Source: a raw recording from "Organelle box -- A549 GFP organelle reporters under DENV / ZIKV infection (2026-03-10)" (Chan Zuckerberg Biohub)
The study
Live human A549 lung adenocarcinoma cells, each well carrying one GFP-tagged organelle marker, are imaged in 3D on a spinning-disk confocal in two uninfected control wells, a dengue-infected well and a Zika-infected well. The collection allows organelles and cell shape to be compared across conditions.

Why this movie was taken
It is one of 8 NPM1 fields from the dengue well (C1); the same marker was filmed in 16 Zika and 32 uninfected fields. It was not chosen for what it shows and may be uneventful. Left panel: GFP-tagged NPM1, a nucleolus marker, as a maximum projection that may not span the full cell depth (gamma 0.7, fixed contrast; the brightest parts can saturate). Right panel: label-free phase of the same field, one plane. There are 4 frames, at 0, 6, 12 and 18 h after the first; filming began a few hours after virus was added, dose not given. Scale 0.353 µm per pixel. No channel shows which cells are infected. Cells can move, divide or detach unseen between frames. Bleaching, drift and focus are uncorrected, and fields of one well may overlap.

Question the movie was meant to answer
Do the NPM1 signal, the nuclei, or the shape and number of cells change over 18 h in a dengue-exposed well, and if so how?

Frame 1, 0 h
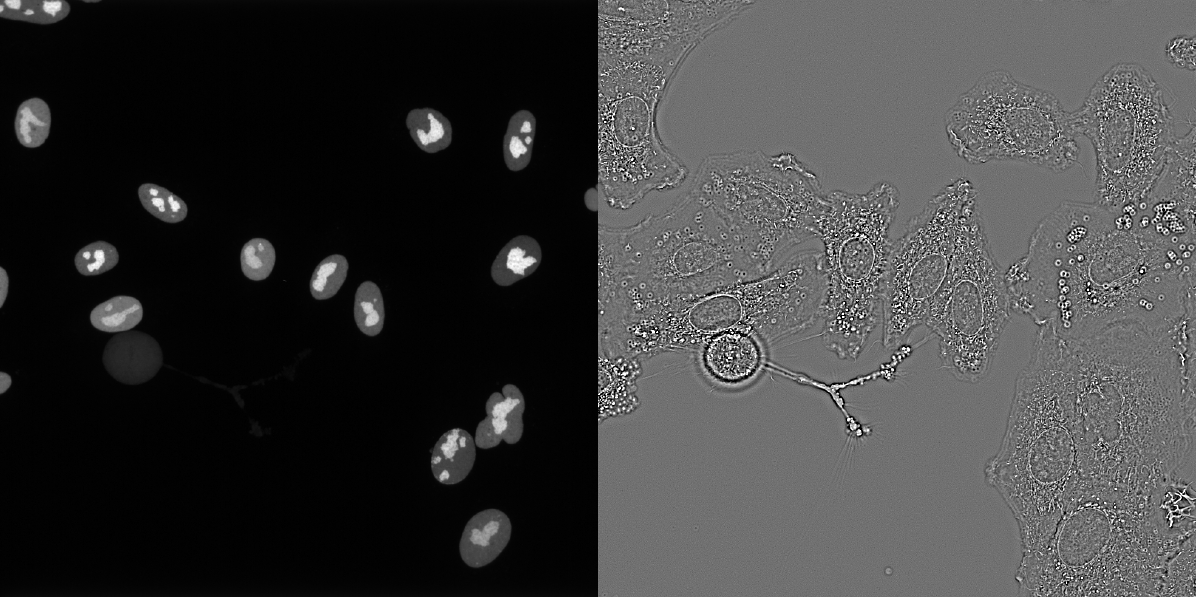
These are A549 lung epithelial cells, and the tagged NPM1 marks the nucleolus, where ribosomal RNA is made and assembled into ribosomal subunits. From other work, NPM1 concentrates in the outer granular component, held there by weak multivalent binding to rRNA and ribosomal proteins [PMC4786410], while a smaller pool exchanges through the nucleoplasm. Its distribution therefore reports nucleolar organisation and, indirectly, ribosome production. Dengue copies its RNA on ER membranes in the cytoplasm, but its capsid protein has been reported in nuclei and nucleoli [PMC3164731], so infection might disturb this compartment or kill the cell.

A few hours after virus addition, nucleolar organisation looks intact. In about 13 whole interphase nuclei, NPM1 forms one to several bright, irregular bodies over a weaker nucleoplasmic pool, as expected of active cancer cells. One nucleus is deeply lobed yet keeps its nucleoli, probably reflecting an earlier faulty division.

Most cells are spread and attached in loose groups with open space beside them. One has rounded up, with dim NPM1 throughout its body and a branched process still anchoring it. A faint NPM1-poor band crosses its middle, as expected where a metaphase plate excludes the dispersed protein, so it is probably in mitosis, with nucleolus and nuclear envelope disassembled; a dying cell is less likely. One cell at the right holds many round vesicles or droplets. None of this identifies infected cells.

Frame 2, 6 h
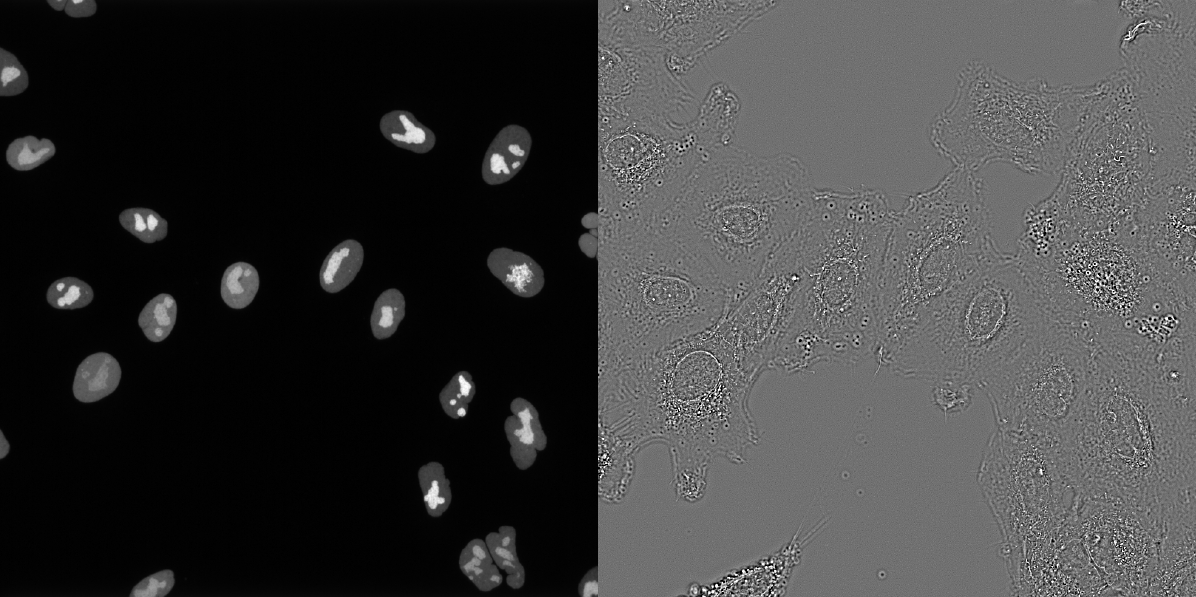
The population is still growing and spreading, with nucleoli largely maintained. Whole interphase nuclei rise from about 13 to 16. Two new pairs in the lower right cluster probably come from unseen divisions: each replaces one larger nucleus (about 230–265 µm² giving way to pairs of 130–170 µm² each) and resembles it in nucleoplasmic NPM1 brightness, and both pairs have already rebuilt nucleoli. Migration across the field edge also adds cells.

The rounded, probably metaphase cell and its branched process are gone, and spread cells occupy that area. Only one extra whole nucleus lies nearby, so a second daughter may have moved farther, the cell may have respread without dividing, or it may have detached; the gap is too long to choose. One large nucleus there (about 230 µm²) has unusually dim nucleoli, only about 1.5 times its nucleoplasm, though its outline is smooth and its nucleoli are sharply bounded. Incomplete nucleolar reassembly, NPM1 release under stress or approaching mitosis could each explain this.

In the vesicle-rich cell, NPM1 has become grainy. Small vesicles now crowd over the nucleus and could distort the light, but the nucleoplasm away from the nucleolus stays as even as in other cells, so some real loosening of the nucleolus is likely. The lobed nucleus persists. No field-wide dengue effect is evident.

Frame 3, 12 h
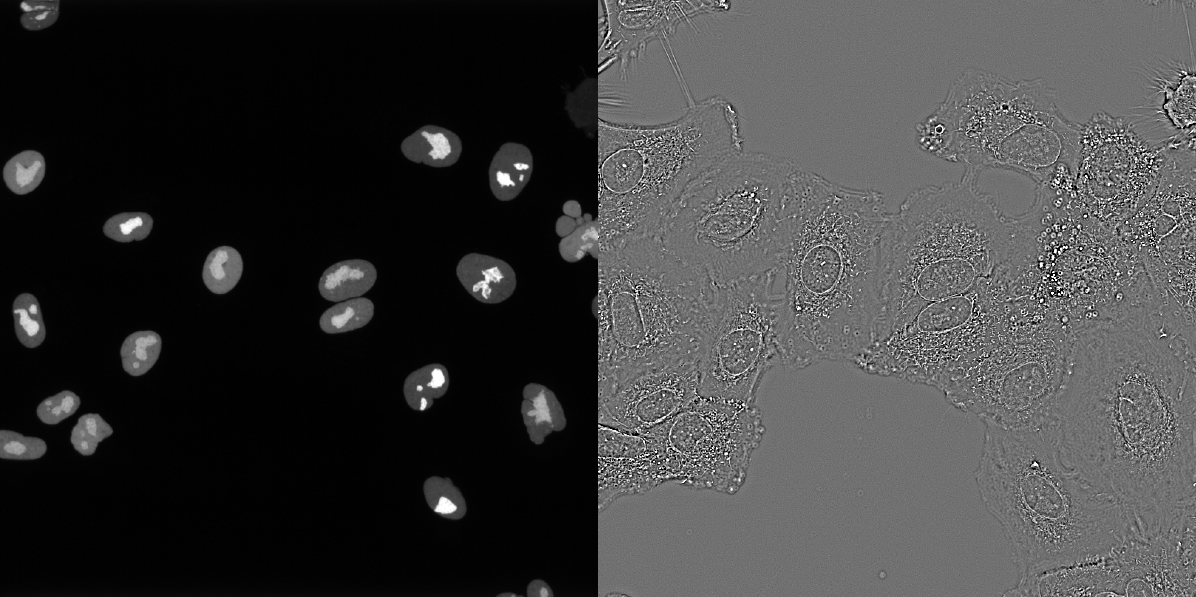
The cells are still dividing and migrating, with no field-wide loss of nucleoli in this dengue-exposed field. In the lower left cluster, the large nucleus with weak nucleolar contrast has been replaced by two smaller nuclei (about 125 and 145 µm²) of similar nucleoplasmic brightness with defined nucleoli. This suggests division, so the earlier nucleus may have been nearing mitosis. That does not settle its dim nucleoli: it still had an intact outline, disassembly normally occupies only a brief part of the cell cycle, and one probable daughter keeps similarly low contrast. A rounded cell at the right edge, with dim, diffuse NPM1, small NPM1 specks and retraction fibres, is probably in mitosis, though its uneven outline leaves death possible. About 15 whole nuclei remain, as migration offsets division; one lower right pair now sits at or beyond the edge.

The two central nuclei came together by movement, each keeping its nucleolus. Three right-hand nucleoli and a left-hand one brighten, and most of these also become more compact, while their nucleoplasm changes little. The nucleolus in the upper of the two central nuclei instead dims by about a fifth, arguing against a uniform response.

In the vesicle-rich cell, NPM1 now forms bright-edged strands around darker gaps. That persistence makes real reorganisation more plausible, although vesicles still lie nearby. Another right-edge cell carries multiple nuclear lobes or micronuclei, probably from faulty mitosis; some of these were already at the field edge earlier.

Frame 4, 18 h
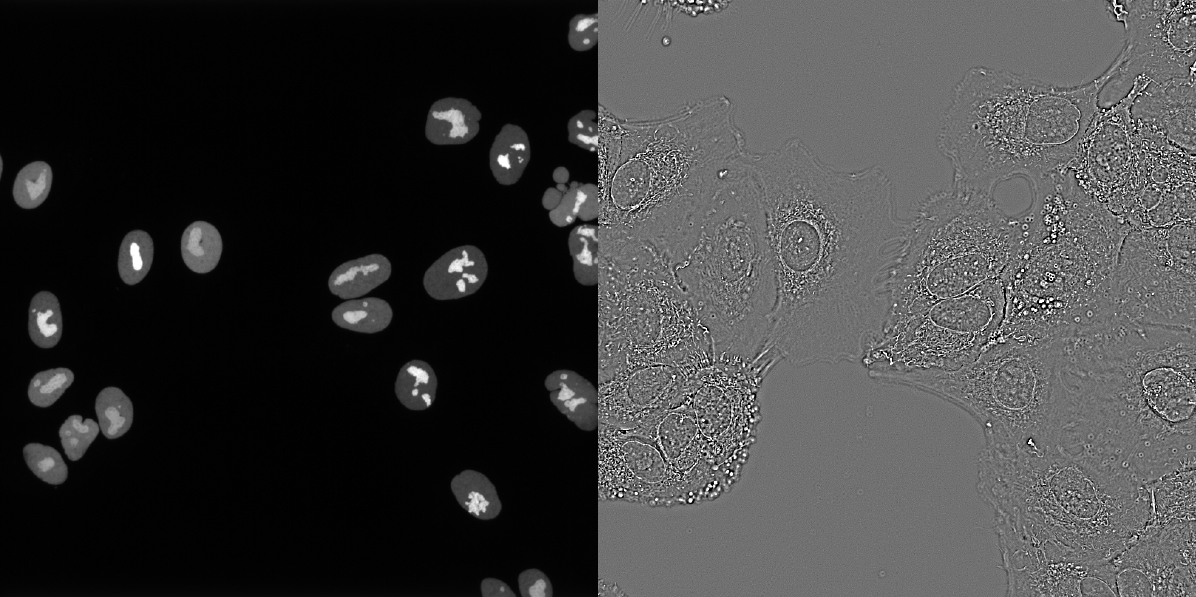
The cells keep growing and rearranging, and every main interphase nucleus in view still holds distinct nucleoli. Nuclei themselves enlarge: nearly all those followed from 12 h are bigger, typically by about 14%, and eight of ten followed from the start have grown 17–57%. Uninfected fields show similar enlargement over the last step, so this fits ordinary growth or flattening. About 15 whole nuclei remain. The rounded right-edge cell is gone. New spread nuclei along that edge fit a completed mitosis, though some could be arrivals, so daughters cannot be assigned. Migration carries the nucleus at the upper left edge out of view, while a neighbour has probably joined the lower left cluster.

Nucleoli remodel individually. In the vesicle-rich cell, the NPM1 strands have become about three separate, smoother bodies, and fewer vesicles overlie the nucleus. This argues against progressive dispersal, but not for any one cause. The lowest right nucleolus changes from compact to grainy and dimmer without vesicles crowding it, the upper central one narrows at unchanged brightness, and a left-hand one becomes a smooth, bright rod. Varying rRNA synthesis or cell-cycle stage could explain this, as could stress. The micronucleated cell survives.

Over 18 h, no uniform NPM1 redistribution or obvious cell loss accompanies dengue exposure here. Without an infection marker, subtler effects remain open.

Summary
NPM1 concentrates in the nucleolus's granular component, where ribosomal subunits assemble, and exchanges with a weaker nucleoplasmic pool. Nucleolar shape and contrast therefore reflect ribosome production, stress and cell-cycle stage. In these A549 cells that organisation held for 18 h while individual nucleoli remodelled.

At 0 h, about 13 whole interphase nuclei had bright nucleoli, and one rounded cell with diffuse NPM1 and a faint NPM1-poor midline band was probably in metaphase. By 6 h it was gone, two new nuclear pairs suggested divisions, and the vesicle-rich cell's nucleolus looked grainy. By 12 h, two smaller nuclei had probably replaced the one with weak nucleolar contrast, another rounded cell lay at the right edge, and the grainy nucleolus had become strands. By 18 h it formed separate, smoother bodies, that rounded cell had gone, and eight of ten nuclei followed throughout had enlarged by 17–57%. Whole nuclei numbered about 13, 16, 15 and 15 as cells probably divided and crossed the field edges. Spread cells stayed attached, and no clear death was seen.

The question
The movie answers this partly. All four frames show that NPM1 stays nucleolar in interphase cells, with no uniform dispersal, brightening or loss. The median nucleolus is about 3–3.6 times brighter than its nucleoplasm throughout. That is below the 4.3–4.9 of two uninfected fields, but it is so from the first frame, does not fall steadily, and a second dengue field reaches 4.4–4.8, so cell-to-cell variation is a likelier reason than progressive infection. Single nucleoli do change, notably between 6 and 18 h. Most nuclei remain smooth ovals and enlarge, with similar late enlargement in uninfected fields. The lobed and micronucleated cells already had those features when first seen, so neither can be credited to dengue. Cells spread and regroup without widespread rounding. The slight rise in number mixes division with migration; whole nuclei roughly doubled in the two uninfected fields, but such small, open fields cannot establish slower growth. The movie cannot say whether dengue caused or prevented any change: infected cells are unmarked, only a few fields were compared, and four frames miss most events.

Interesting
1. The vesicle-rich cell's nucleolus went from a compact mass to grains, strands and separate bodies, while its nucleus grew from about 200 to 310 µm². This could be reversible remodelling linked to altered rRNA synthesis or stress. Confidence that the change is real is moderate: its nucleoplasm stays even under the vesicles, and equally uneven nucleoli occur occasionally in an uninfected field, though vesicles may still distort the light at 6 h. The cause is unknown. Faster 3D imaging with rRNA labelling, lipid-droplet and lysosome dyes, and later dengue staining would test it.

2. Nucleolar-to-nucleoplasmic NPM1 contrast differs between neighbours, from about 1.5 to 6.5, and probable daughters resemble the nucleus they replaced in nucleoplasmic NPM1. Tag expression or nucleolar state may be inherited. The variation is clear and also occurs in uninfected cells; inheritance is uncertain, since nucleolar brightness can shift between parent and probable daughters. Continuous lineage tracking, with total NPM1 and nascent rRNA measured in sisters, would separate these explanations.

3. The lobed and micronucleated cells survive while keeping NPM1-rich nucleoli in their main nuclei. They may tolerate earlier division errors. Survival is well supported while they are in view; origin and continued proliferation are guesses. DNA, lamin and centromere labelling with longer tracking in infected and control wells would test this.

